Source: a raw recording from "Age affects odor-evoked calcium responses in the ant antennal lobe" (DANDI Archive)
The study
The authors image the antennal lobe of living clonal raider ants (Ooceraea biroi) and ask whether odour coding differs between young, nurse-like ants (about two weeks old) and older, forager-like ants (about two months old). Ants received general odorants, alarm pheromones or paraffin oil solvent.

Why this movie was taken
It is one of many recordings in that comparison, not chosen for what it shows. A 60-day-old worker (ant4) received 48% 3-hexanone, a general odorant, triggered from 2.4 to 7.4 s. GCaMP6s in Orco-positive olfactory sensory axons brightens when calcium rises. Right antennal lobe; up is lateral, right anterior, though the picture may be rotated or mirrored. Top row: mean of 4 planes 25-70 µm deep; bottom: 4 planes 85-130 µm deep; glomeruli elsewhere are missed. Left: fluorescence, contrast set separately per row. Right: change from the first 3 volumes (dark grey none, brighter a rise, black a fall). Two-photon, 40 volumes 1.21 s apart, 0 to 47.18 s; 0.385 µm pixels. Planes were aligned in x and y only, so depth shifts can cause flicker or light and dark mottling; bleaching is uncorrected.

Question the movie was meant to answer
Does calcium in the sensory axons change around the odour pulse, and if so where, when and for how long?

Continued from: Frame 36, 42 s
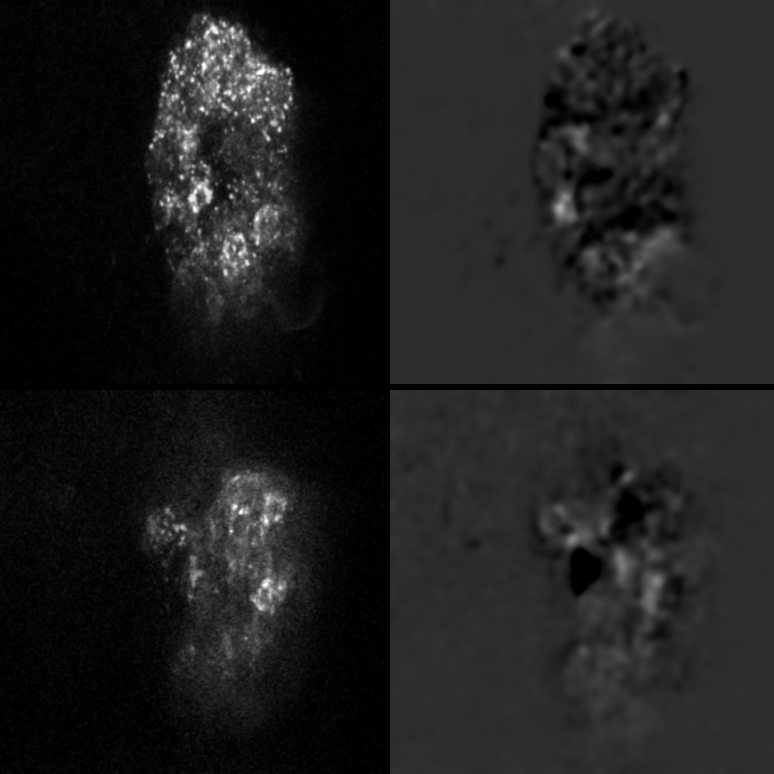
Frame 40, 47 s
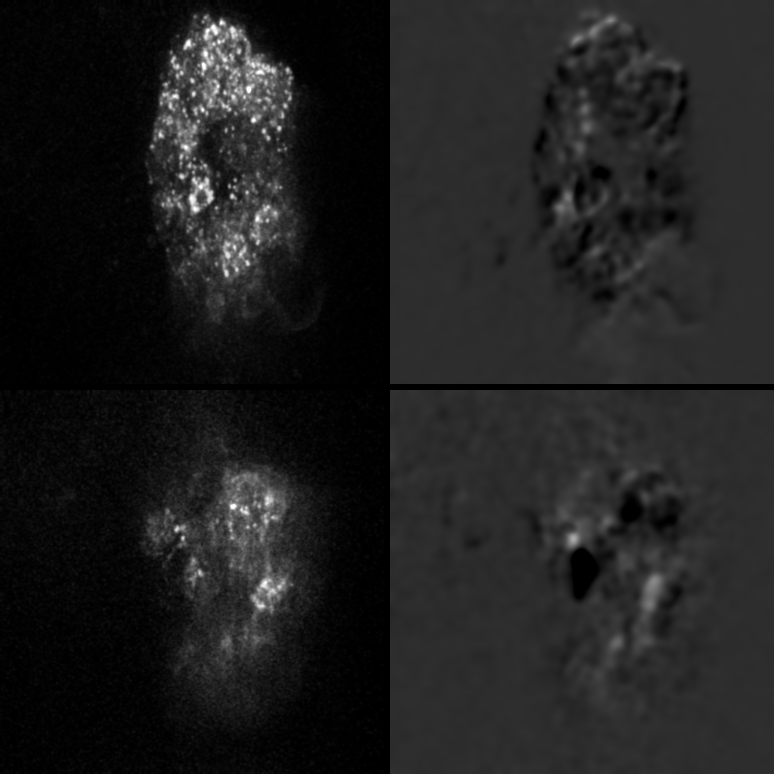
The deep anterior glomerulus ends the recording with its sensory-axon calcium still apparently raised about 40 seconds after the pulse. Its signal survives as one elongated patch, about 30% above baseline at 47 s, roughly a third of its height at 10 s, while the central glomerulus fades almost to baseline. Lingering odour, prolonged receptor activity or slow calcium clearance could sustain it, and lasting displacement may contribute; there is no return to baseline to show when the response ends.

The shallow medial pair flashes at 44 s and is gone by 45 s, with the adjoining anterior rise weakening alongside it. Once again this is too fast for GCaMP6s decay, so movement is likelier than a new burst.

The more medial shallow posterior patch dims from 45 s, and the lateral one breaks into a string of specks close to baseline. Light and dark edges outline the bright-rimmed glomerulus beside them, so movement distorts this last stage. Even so, patches that switched on together, held for tens of seconds and now fade look more like a slow odour response than displaced tissue, and they fade similarly in a second 3-hexanone trial. The best-supported response remains the deep anterior-central group recruited around 6–8 s, with these patches a probable later addition.

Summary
Orco-positive sensory neurons carry odour-evoked spikes from the antenna to glomeruli, where calcium entering their terminals brightens GCaMP6s. Before 3-hexanone, the axons show resting fluorescence and no glomerulus stands out. A deep anterior glomerulus, its medial neighbour and, more weakly, an anterolateral one brighten from 6 s, and a central and another near-medial glomerulus from 7 s; all peak at about 10 s, when the anterior one has doubled its fluorescence. The near-medial one has lost half its rise by 15 s and the central one by about 21 s. The anterior glomerulus falls to half its peak only at about 35 s and is still some 30% raised at 47 s. A deep posterior glomerulus is only about 10% raised from 4 s. Two shallow posterior patches switch on together at 10 s, hold for tens of seconds and fade late. Most densely speckled lateral neuropil shows no sustained rise. The shallow medial pair repeatedly appears and vanishes, too quickly for GCaMP6s decay. Together with mottling and a partly opposing deep glow, this suggests that the lobe moves in depth, most strongly at 30-35 s.

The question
Yes for where and when, only partly for how long. Sensory-axon calcium rises in a few deep glomeruli, chiefly the anterior-central group, beginning at 6-7 s, late in the pulse, and peaking at about 10 s. A second 3-hexanone trial in the same ant repeats these onsets. It also repeats the two shallow posterior patches, which are absent from this ant's alarm-pheromone trial, so they are probably late or odour-offset responses. The weak posterior rise at 4 s does not repeat and is doubtful. Duration differs between glomeruli, from several seconds to more than the 40 s left after the pulse; the anterior one's true end is unknown, because movement contaminates the late frames and recording stops first. Long calcium does not prove long firing: in flies, strong odour leaves terminal calcium high after the electrical response has ended (PMC4994068). The shallow medial changes are probably movement. No solvent trial was compared, and one ant cannot show an effect of age.

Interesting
1. Glomeruli differ in onset and decay, so timing as well as identity might carry odour information. The shallow posterior patches start only after the pulse is switched off, as offset-responding sensory neurons would. I am fairly sure of the early order, less so of later decay. A photoionisation detector measuring odour arrival and clearance, pulses of several lengths, and a structural marker correcting depth would separate offset firing from delayed odour, slow calcium and movement.

2. The deep bright strand dims in place from early in the pulse and loses about half its fluorescence by the end. It also dims in the second 3-hexanone trial, yet brightens strongly in the alarm-pheromone trial. It may therefore hold alarm-responsive axons whose resting calcium is lowered by 3-hexanone, perhaps through presynaptic inhibition, as fly sensory terminals receive (PMC4994068). The small lateral dip, which lasts to the end, could share that cause. Drift in depth and bleaching are equally plausible, so confidence is low. Solvent trials and GABA-receptor blockers, with the structural marker, would test it.

3. A shallow posterior glomerulus keeps a bright rim and dim centre throughout. Its sensory terminals may occupy the outer shell, as olfactory axons do in honeybee glomeruli (PMC4148592). I am fairly sure of the ring, less of its cause, since expression or the optical section could contribute. Synaptic-marker staining with co-labelled projection-neuron dendrites would show whether inputs are confined to the rim.

